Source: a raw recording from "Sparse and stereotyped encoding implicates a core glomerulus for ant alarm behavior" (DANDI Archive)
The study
The authors image odour-evoked calcium signals in the antennal lobe, the brain's first smell centre, of living clonal raider ants (Ooceraea biroi). They ask how alarm pheromones are represented across glomeruli and how alike this is between individuals. Ants received alarm pheromones, general odorants or paraffin oil (negative control).

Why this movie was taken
It is one of many recordings, from the unilateral alarm pheromone set, and was not chosen for what it shows. A worker 97-104 days into adulthood received the alarm pheromone 4-methyl-3-heptanol (48%) from 2.3 to 7.3 s. GCaMP6s in olfactory sensory neuron axons brightens as calcium rises. Right antennal lobe, two-photon; up is lateral, right is anterior, but the picture may be rotated or mirrored. Maximum projection of 8 of 33 planes (35-140 µm deep, 15 µm apart), so depth is lost. Left: fluorescence, dim planes brightened. Right: largest dF/F among the planes against the first two volumes, black 0% or less, white +150%; falls are not shown, and movement or depth drift can cause speckle, patches or bright edges. Sideways movement was corrected. 40 volumes, about 1.2 s apart, 0-47.18 s; 0.385 µm per pixel.

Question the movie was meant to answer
Does fluorescence in the antennal lobe change around the odour pulse, and if so where, when and for how long?

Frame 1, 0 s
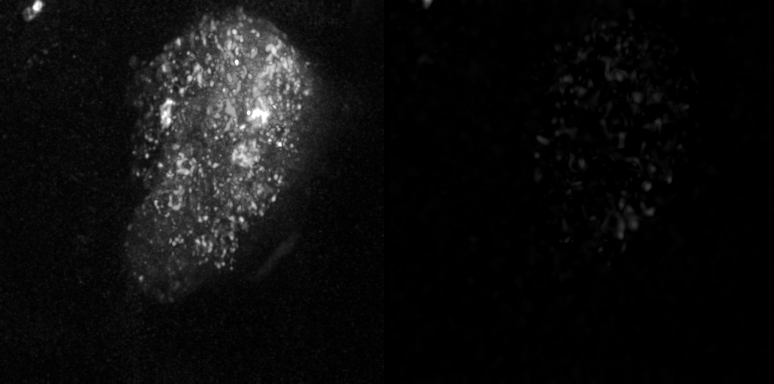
The antennal lobe is the ant's first smell centre, where axons of olfactory sensory neurons from the antenna end in glomeruli. In insects generally, neurons sharing a receptor converge on the same glomerulus, so an odour is encoded by which glomeruli its axons excite. Odorant opens receptor channels on the antenna, spikes reach the axon terminals, and calcium entering there drives transmitter release onto projection and local neurons; GCaMP6s reports that calcium, though its slow decay outlasts the spikes. The experiment asks which terminals the alarm pheromone 4-methyl-3-heptanol recruits, and for how long.

At 0 s, more than two seconds before the pulse, the sensory axons are at rest. The lobe is packed with GCaMP6s-bearing terminals, seen as dense puncta with a few brighter clusters at its centre and edge, while its tapered end is dimmer and smoother. This brightness mixes sensor amount, resting calcium and axon density, and depths overlap, so it does not map activity. The dF/F is only faint, scattered specks with no glomerulus-sized focus; because this volume helps define the baseline, low values are expected, and the specks probably reflect small movement or noise, although spontaneous firing cannot be excluded.

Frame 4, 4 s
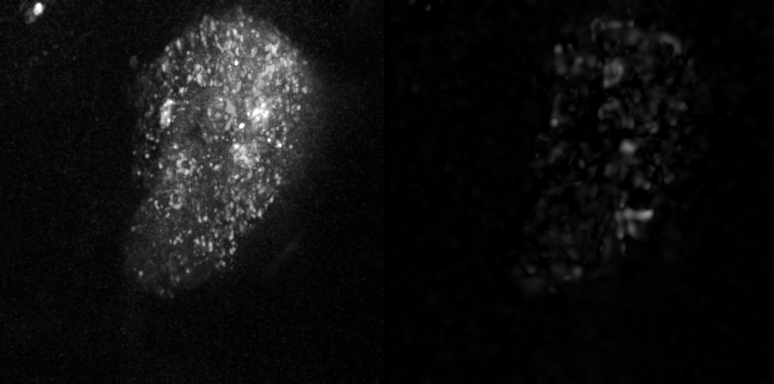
The lobe is now about a second into the odour pulse, and its sensory axon terminals show no rise that can yet be called a response, because the tissue shifts at the same moment. Before onset the dF/F specks changed place from volume to volume, and they were still weak as the pulse began. Now three more compact rises stand out: a small one near the lobe's centre, a broader, irregular one at the edge close to the tapered end, and a slightly fainter ring in the rounded part. If real, they would mean that 4-methyl-3-heptanol has excited a few sets of receptor neurons whose spikes admit calcium at their terminals, with most of the lobe left quiet.

However, a strand beside the tapered end fades in the same step and many puncta change shape, so the brain has probably moved in depth. The central rise also lies over terminals that were already bright at rest, where a small shift would show strongly. In other recordings of the alarm pheromones from this set, clear foci mostly begin later, about 5 to 10 s into the recording, probably because odour takes time to reach the antenna. Persistence in the same place would favour calcium.

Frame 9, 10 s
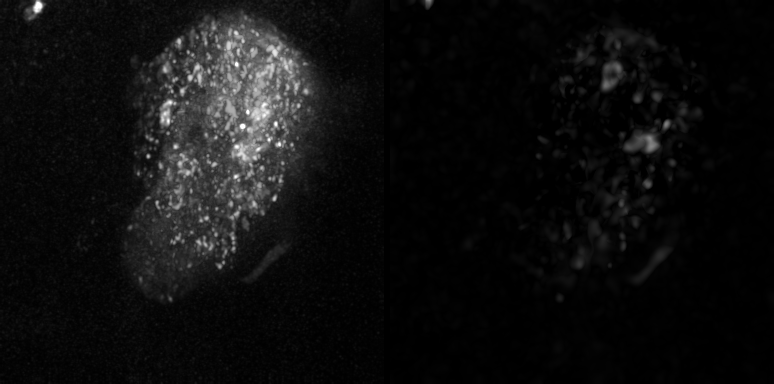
Within about 2 s of the pulse ending, sensory axons near the lobe's centre switch on what is probably the odour response. The half of the central group farther from the lobe's middle, an angular patch, rises from under 10% at 7 s to about 60% by 10 s, and a punctum joined to it by a thin process rises with it, as axons and terminals of one glomerulus might. Their fluorescence brightens too. In another recording of this odour from the same ant, and in one with the related pheromone 4-methyl-3-heptanone, a focus switches on in this place between about 5 and 9 s. The lag behind the pulse probably reflects odour travelling to and building up at the antenna. The half nearer the middle flickers from 4 s onward over terminals bright at rest, so its early rise is less trustworthy.

A ring-like patch in the rounded part, faint at 4 s, is clear by 5 s and fixed in place through 10 s. It could be a second responding glomerulus, but it rises sooner than the clear responses in those other recordings, and at the first tissue shift. The patch near the tapered end weakens, returns and is gone at 10 s, too erratic for calcium decay, so movement probably explains it. Most terminals show no sustained rise.

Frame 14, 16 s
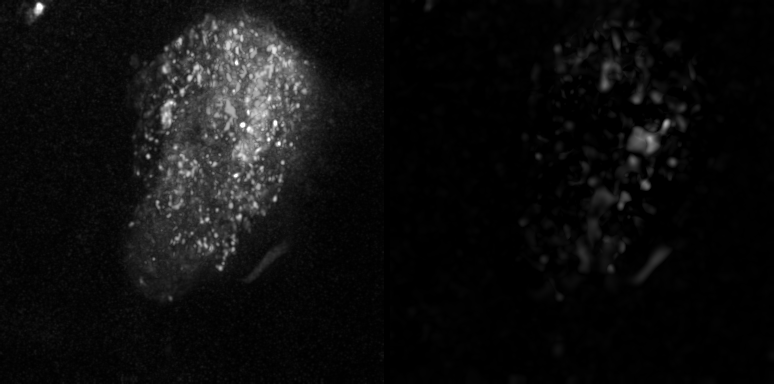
Four to eight seconds after the odour ended, the central terminals hold a strong signal, as expected of a continuing response. The angular half climbs to nearly +100% around 15 s and its linked punctum stays at about +50 to 60%, and both keep their place while tissue elsewhere shifts. GCaMP6s decay alone should make them fade, so these axons are probably still driven, perhaps because pheromone lingers at the antenna. In a much steadier recording from another ant given the same odour, a focus likewise rises at 7 to 9 s, plateaus and outlasts the pulse by tens of seconds. A related study also takes its peak response from volumes 9 to 14 of a 5 s pulse trial [PMC11265976]. The half nearer the lobe's middle rises and falls between volumes, so depth movement distorts its strength.

The ring-like patch persists but is incomplete and somewhat weaker by 16 s, compatible with slow decay or altered focus. The patch by the tapered end reappears strongly at 13 s as the outside strand fades, then is lost as the strand returns. That pairing, also seen at 4 s, strengthens the case for movement there. The angular half and punctum stay bright in both states, so this flicker does not explain them.

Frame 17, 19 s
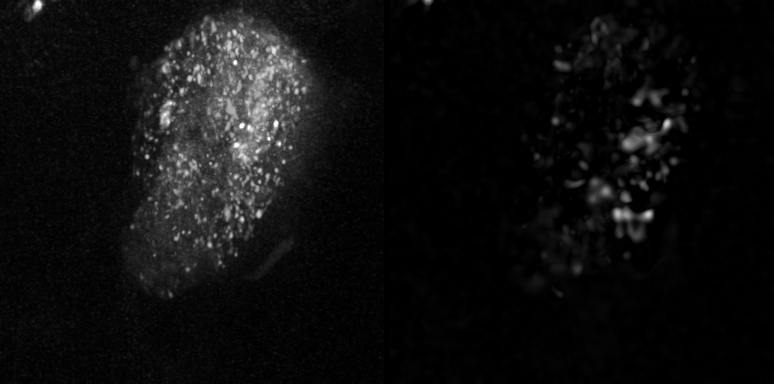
About 9 to 12 s after the pulse ended, the central group of terminals still holds its response. The angular half stays at roughly +65 to 80% and the linked punctum near +60 to 75%, strongest around 17 s and little lower by 19 s. GCaMP6s decay alone should have dimmed them more, so the axons are probably still receiving drive from residual odour. A depth shift is a poor explanation for both, because they stay raised as nearby structures come and go.

The edge near the tapered end brightens again, faintly at 17 s and strongly by 18-19 s, as a bar with hanging loops. The outside strand is still raised at 18 s, so the simple pairing I described at 16 s does not hold. Even so, puncta along this edge rearrange in the fluorescence, so tissue movement is more likely than a late response, though calcium cannot be excluded.

The ring-like patch, variable through 18 s, is no longer distinct at 19 s, while thin outlines and new small foci appear elsewhere. Its loss could be signal decay, but this widespread change also fits a shift in depth.

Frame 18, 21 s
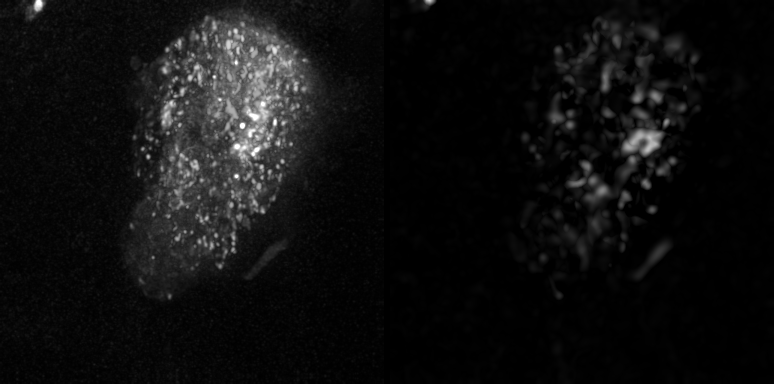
About 13 to 14 s after the pheromone ended, the central group of sensory terminals has not faded: its raised signal takes the form of a compact, irregular ring around a darker core. GCaMP6s decay alone would only dim it, so these axons are probably still being driven. The hollow shape probably reflects terminals crowding a glomerulus's rim, as known in some insects. Two other recordings from this ant, one with this odour and one with the related ketone, show a similar hollow focus in the same place, so a punctum moving aside is a less likely cause. A smaller cluster toward the tapered end also stays raised, with its puncta rearranged.

The bar with loops at the edge disappears while the strand outside the lobe returns and nearby puncta change arrangement. This again favours depth movement there, although the mismatch at 18 s shows that the pairing is not strict. Weak patches now spread over much of the lobe and into the tapered end, more like altered focus than broad recruitment. The shift may bring more of the central glomerulus into view and exaggerate its gain at this step.

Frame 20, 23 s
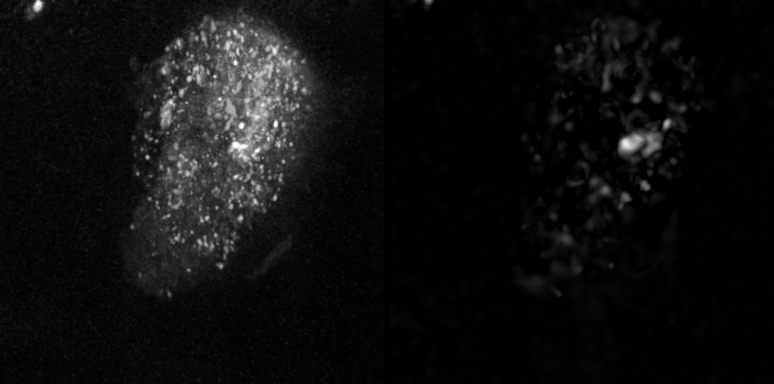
About 15 to 16 s after the pheromone ended, the two halves of the central group part ways. The half nearer the lobe's middle reaches its strongest signal so far, while the angular half slips from about +90% to +65% and its linked punctum changes little. The ring opens at 22 s and by 23 s reads as two adjoining foci. If terminals of one glomerulus shared one odour drive, they should rise and fall together, so the brighter half is probably exaggerated by movement while the angular half may be starting to decay; two neighbouring glomeruli with different activity are also possible.

The bright half lies over terminals that were bright at rest, and neighbouring bright puncta dim or disappear in the same step, so tissue moving in depth may be bringing brighter terminals into view. Most weak patches elsewhere in the lobe dim and, outside it, the strand again drops in dF/F, consistent with continuing movement. The location of the response is consistent, but the strength of the bright half is unreliable.

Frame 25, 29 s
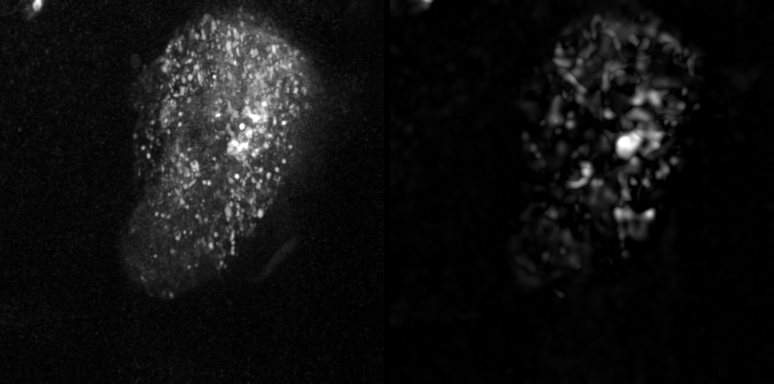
About 17 to 22 s after the pheromone ended, the central response is slowly declining beneath large swings caused by movement. The half nearer the lobe's middle stays high at 24 s, drops sharply by 25 s, is weak at 27 s, then returns to the top of the display range by 29 s. Patches across the rounded part and tapered end dim and return on the same schedule, and the fluorescent cluster at the centre fades and reappears, so depth movement probably sets most of that half's strength.

The angular half swings much less, lying at about +40 to 65%, below its level at 15-22 s. The linked punctum does the opposite of the lobe: it is at its brightest near 27 s, when most patches are dim, and falls sharply by 29 s as they return. That surviving signal is probably residual calcium in the odour-driven axons. By 29 s the looped bar near the tapered end is back, as at 18-19 s, with rearranged puncta. Its recurrence without another odour pulse favours tissue returning to a similar position, although spontaneous, widespread firing cannot be excluded.

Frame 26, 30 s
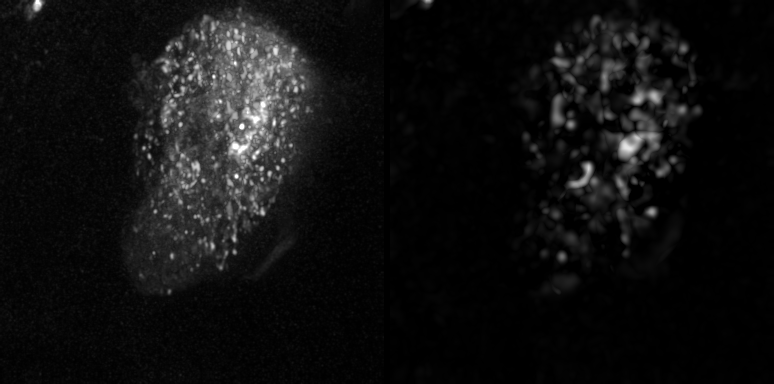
About 23 s after the pheromone ended, the central sensory terminals still show the strongest rise in the lobe, but it drops from its 29 s peak within one volume and a darker notch appears in it. GCaMP6s decay could account for some dimming, but not for the changes elsewhere in the same step. The looped bar near the tapered end vanishes, leaving a beaded row and one isolated punctum, while the strand outside the lobe faintly returns in dF/F and shows more clearly in fluorescence. This exchange, seen before, again favours tissue shifting in depth over terminals abruptly falling silent.

Between the centre and the tapered end, a curved group of terminals becomes a smoother, more continuous crescent. Its position is steady, so lasting calcium in one glomerulus is possible, but a sharper outline with only modest brightening also fits displaced, in-focus terminals. Nothing here points to a new odour-driven response.

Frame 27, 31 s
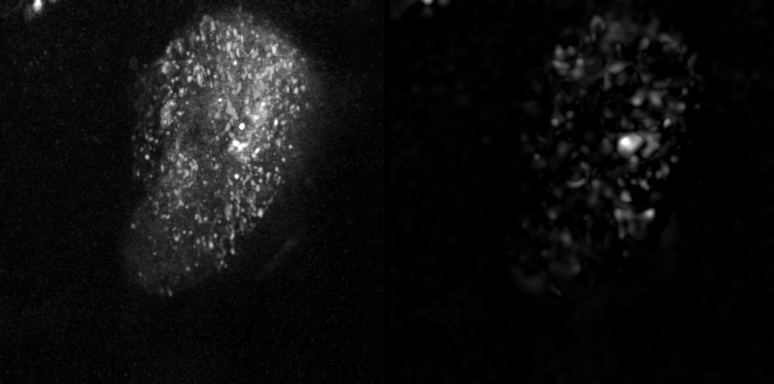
About 24 s after the pheromone ended, the central sensory terminals brighten again while much of the surrounding lobe dims. The notch seen at 30 s fills in, leaving a compact bright focus beside a dimmer, bent one. If this is calcium, these axons are receiving fresh drive, because GCaMP6s decay can only lower the signal. However, the looped bar near the tapered end returns in the same step, and the strand outside the lobe thins in fluorescence and almost disappears in dF/F, so the tissue has probably shifted back in depth.

The crescent of terminals between centre and tapered end shrinks to a faint, thin arc, which weakens my suggestion at 30 s of lasting calcium in one glomerulus. An elongated patch in the rounded part fades too. The central focus is again what survives the shift, so its location remains the most reliable feature, but its fluctuating strength cannot be read as changes in firing.

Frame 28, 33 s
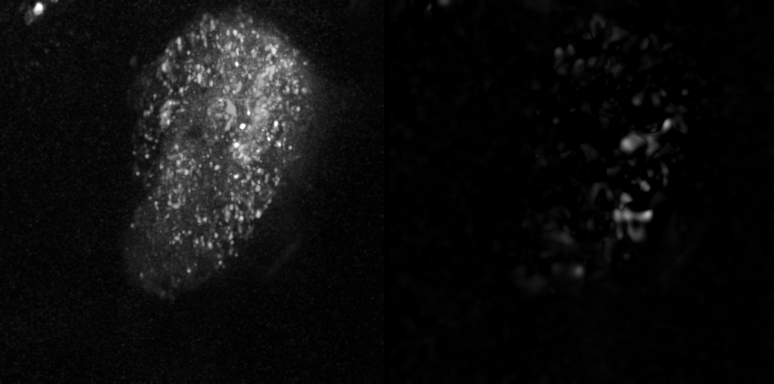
About 25 s after the pheromone ended, the central sensory terminals lose much of their raised signal, and weaker patches through the rounded part dim with them. The central group keeps its place and its two-part outline, so falling calcium is possible. However, its bright fluorescent cluster breaks up in the same step, while a smoother rounded patch and an edge cluster come into view elsewhere in the lobe, so different terminals are probably entering focus.

The looped bar near the tapered end instead strengthens, with clearer loops, and a punctum beside the central group and a patch in the tapered end also stand out. At 29 and 31 s the bar and centre were bright together; now they part, so a single back-and-forth depth shift is too simple. Tilting or uneven deformation of the tissue could explain this, as could separate calcium changes. Without a new pulse, the bar is unlikely to be a fresh odour response.

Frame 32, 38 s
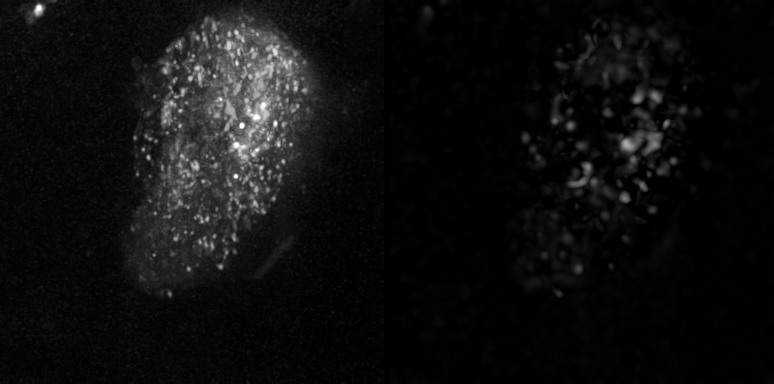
Around 27 to 31 s after the pheromone ended, the central response is still fading, while movement makes part of it seem to vanish and return. The half of the central group nearer the lobe's middle falls to a weak signal, stays low through 36 s, then rebounds within one volume by 38 s. A pair of foci farther into the rounded part, the crescent toward the tapered end and many scattered puncta rise in the same step. If this is calcium, receptor neurons serving much of the lobe would have to fire together without a new pulse. Depth movement is more likely, because the bright fluorescent cluster at the centre reappears as the smoother patch beside it shrinks, and the crescent returns much as at 30 s, again without the looped bar.

The bar vanishes at 34 s as the outside strand brightens, partly returns by 36 s as the strand dims, then is lost again. The punctum linked to the central group holds at about +40% through the low phase and is a little lower at 38 s, and the angular half keeps a variable remnant of about +10 to 45%. Both lie below their levels at 13-22 s, so slowly decaying calcium in the odour-driven axons probably persists beneath the movement.

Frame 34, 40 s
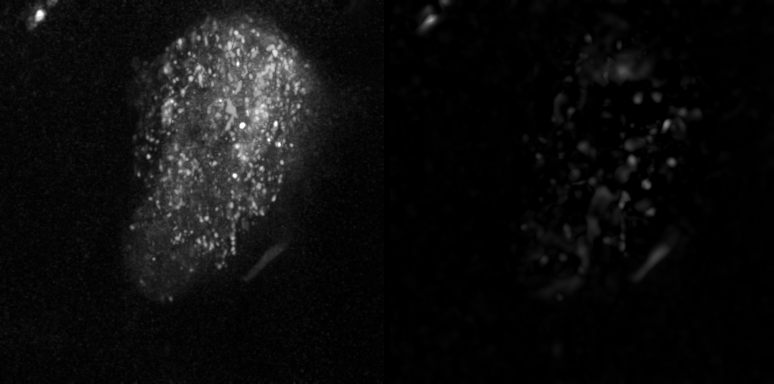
About 32 to 33 s after the pheromone ended, the central sensory terminals lose the rebound seen at 38 s. One of the two parts has mostly gone by 39 s, and only a dim patch is left at 40 s. GCaMP6s could decay this fast if firing stopped, but the crescent thins and disappears over the same steps while smooth, elongated patches appear toward the tapered end and a diffuse one strengthens in the rounded part. Different tissue is therefore probably coming into focus.

Structures outside the lobe support this: by 40 s the strand is sharp and strong in both fluorescence and dF/F, and a separate bright body far from the lobe lengthens and gains dF/F with it. The beaded row near the tapered end also returns, as at 30 s, without the looped bar. The paired foci in the rounded part remain, though smaller, so some local calcium elevation is possible, but nothing here resembles a new odour response.

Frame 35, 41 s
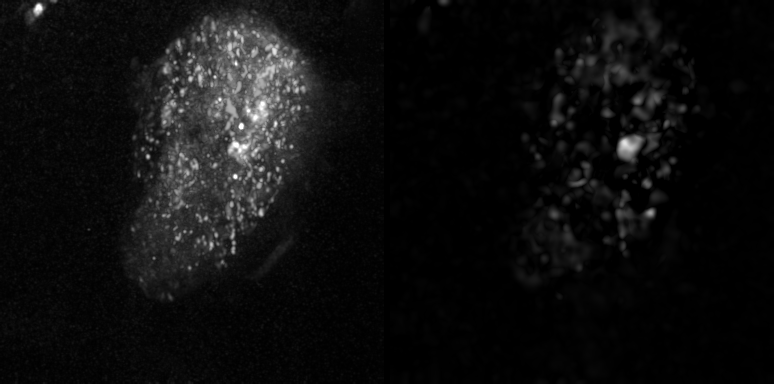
About 34 s after the pheromone ended, the central sensory terminals regain a strong signal within one volume, going from a dim patch to a compact, filled focus beside a fainter angular one. GCaMP6s can rise this fast if axons fire a burst, so spontaneous activity is possible. However, the bright fluorescent cluster at the centre reappears in the same step, while the strand and the distant bright body outside the lobe nearly lose their dF/F, so the tissue has more likely moved back in depth.

Other terminals fit that reading: the smooth elongated patches toward the tapered end disappear, curved outlines return where the crescent lay, and the paired foci in the rounded part give way to larger, irregular patches. The beaded row stays, and a punctum beside it brightens without the full looped bar, so the tissue has not simply returned to its 29 s position. The centre's location recurs, but this late rebound is not evidence of a new odour response.

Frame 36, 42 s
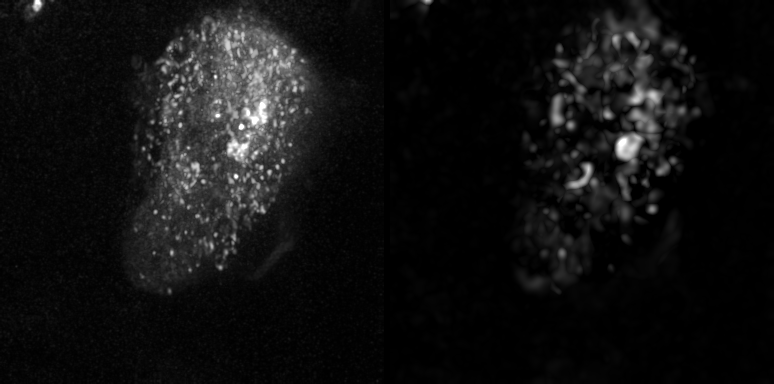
About 35 s after the pheromone ended, the central sensory terminals rise further, and terminals across much of the lobe rise with them. The central focus becomes rounder and brighter as its angular neighbour fades. The crescent toward the tapered end re-forms as a smooth, strong hook, an elongated patch at the rounded part's edge strengthens, and the patches between that part and the centre brighten and partly merge. If this is calcium, many glomeruli would be gaining activity together without a new pulse, as in a spontaneous burst or shared input.

Depth movement remains more likely. The pattern resembles that at 38 s, the beaded row breaks up in both fluorescence and dF/F, and many puncta are rearranged. The outside strand faintly returns in dF/F while the centre still rises, so their opposition at 41 s is not a strict rule. Uneven tissue deformation could explain this, but some real calcium rise at the centre cannot be excluded.

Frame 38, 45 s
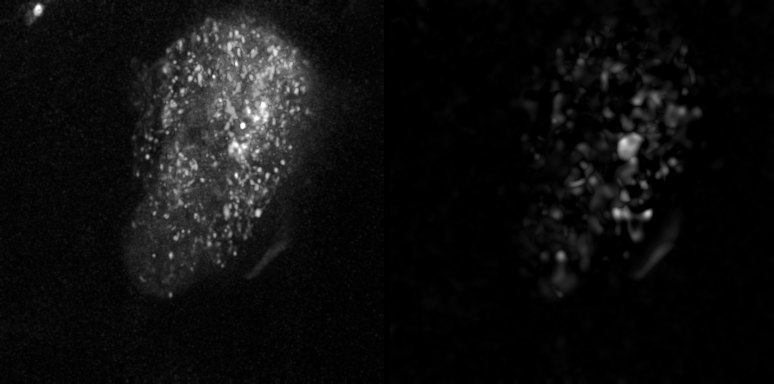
About 37 to 38 s after the pheromone ended, the central sensory terminals keep a strong signal through 44 s and dim only modestly by 45 s, while terminals around them fall much further. If this is calcium, the central axons are still elevated as a widespread burst elsewhere ends, and GCaMP6s could decay this quickly. However, the crescent breaks into a thin remnant within one volume, the elongated patch at the rounded part's edge nearly goes, and puncta rearrange in fluorescence, so the tissue has more likely shifted in depth.

The looped bar near the tapered end starts at 44 s as two separate foci and joins by 45 s, when a focus in the tapered end also brightens. The outside strand fades in dF/F at 44 s, then returns strongly alongside the bar. As at 18 s, both are raised together, so one simple depth shift cannot explain everything; uneven deformation fits better. The bar's return without another pulse again argues against an odour response there.

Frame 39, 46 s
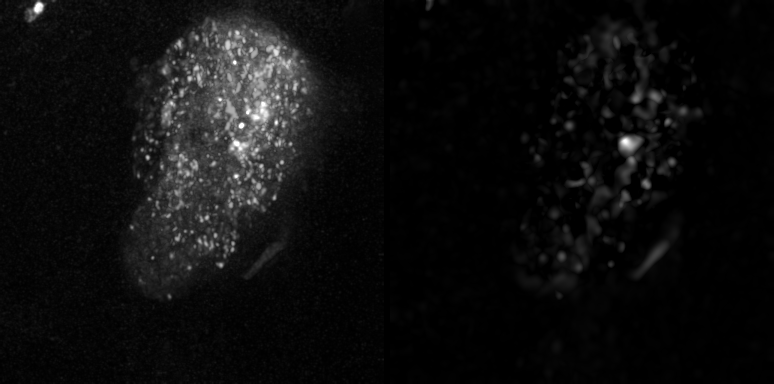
About 39 s after the pheromone ended, the central odour response has largely faded, although one spot still looks bright. The angular half is down to little over +10% and its linked punctum to about +20%, close to the end of a slow decay. The half nearer the lobe's middle instead gains signal at one side, becoming a smaller, wedge-shaped focus with a bright peak, while the looped bar near the tapered end vanishes within one volume. GCaMP6s decay cannot raise a signal, so a subset of axons could have fired again, but in fluorescence the central cluster tightens into sharper puncta and the row beneath the bar is rearranged, so refocusing more probably makes the peak.

The strand outside the lobe strengthens in dF/F, the distant bright body faintly returns, and smooth patches lengthen between centre and tapered end, much as at 40 s. Then the centre was dim; now one side is bright, so this part does not follow a single depth state, as uneven deformation would allow. So late a rise, without another pulse and without the angular half, is not evidence of an odour response.

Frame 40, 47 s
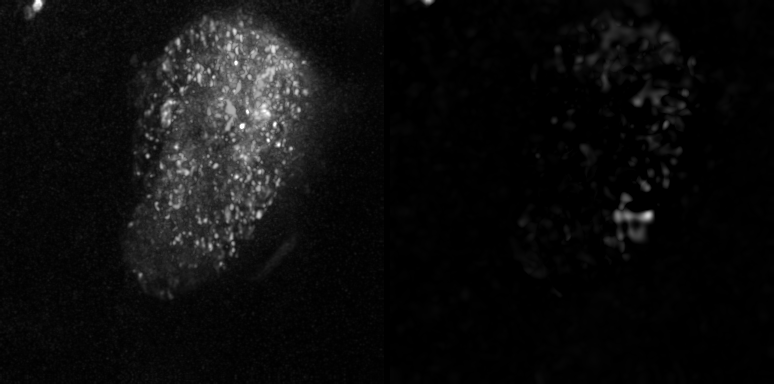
About 40 s after the pheromone ended, the last strong central signal disappears: the half nearer the lobe's middle goes from near peak to background within one volume. Spikes can stop that abruptly, but GCaMP6s would normally leave a fading remnant. The bright central cluster also disappears in fluorescence, while a smooth patch and an edge cluster appear in the rounded part, much as at 33 s, so these terminals have probably left focus. The angular half and its linked punctum change little in this step and keep only about +15 to 20%, consistent with a slow return toward rest. The looped bar near the tapered end returns strongly as the outside strand nearly vanishes in dF/F, and the distant bright body shifts position, consistent with the whole tissue moving.

The recording therefore ends with a probable odour response nearly over. The angular half and punctum began to rise around 7 to 10 s, peaked at about 13 to 22 s and faded over the next 20 s or more, a course also seen at this place in the same ant's other trials. The ring-like patch that rose during the pulse is a weaker candidate, because it rose unusually early and as the tissue moved. Other responses hidden beneath the movement cannot be excluded.

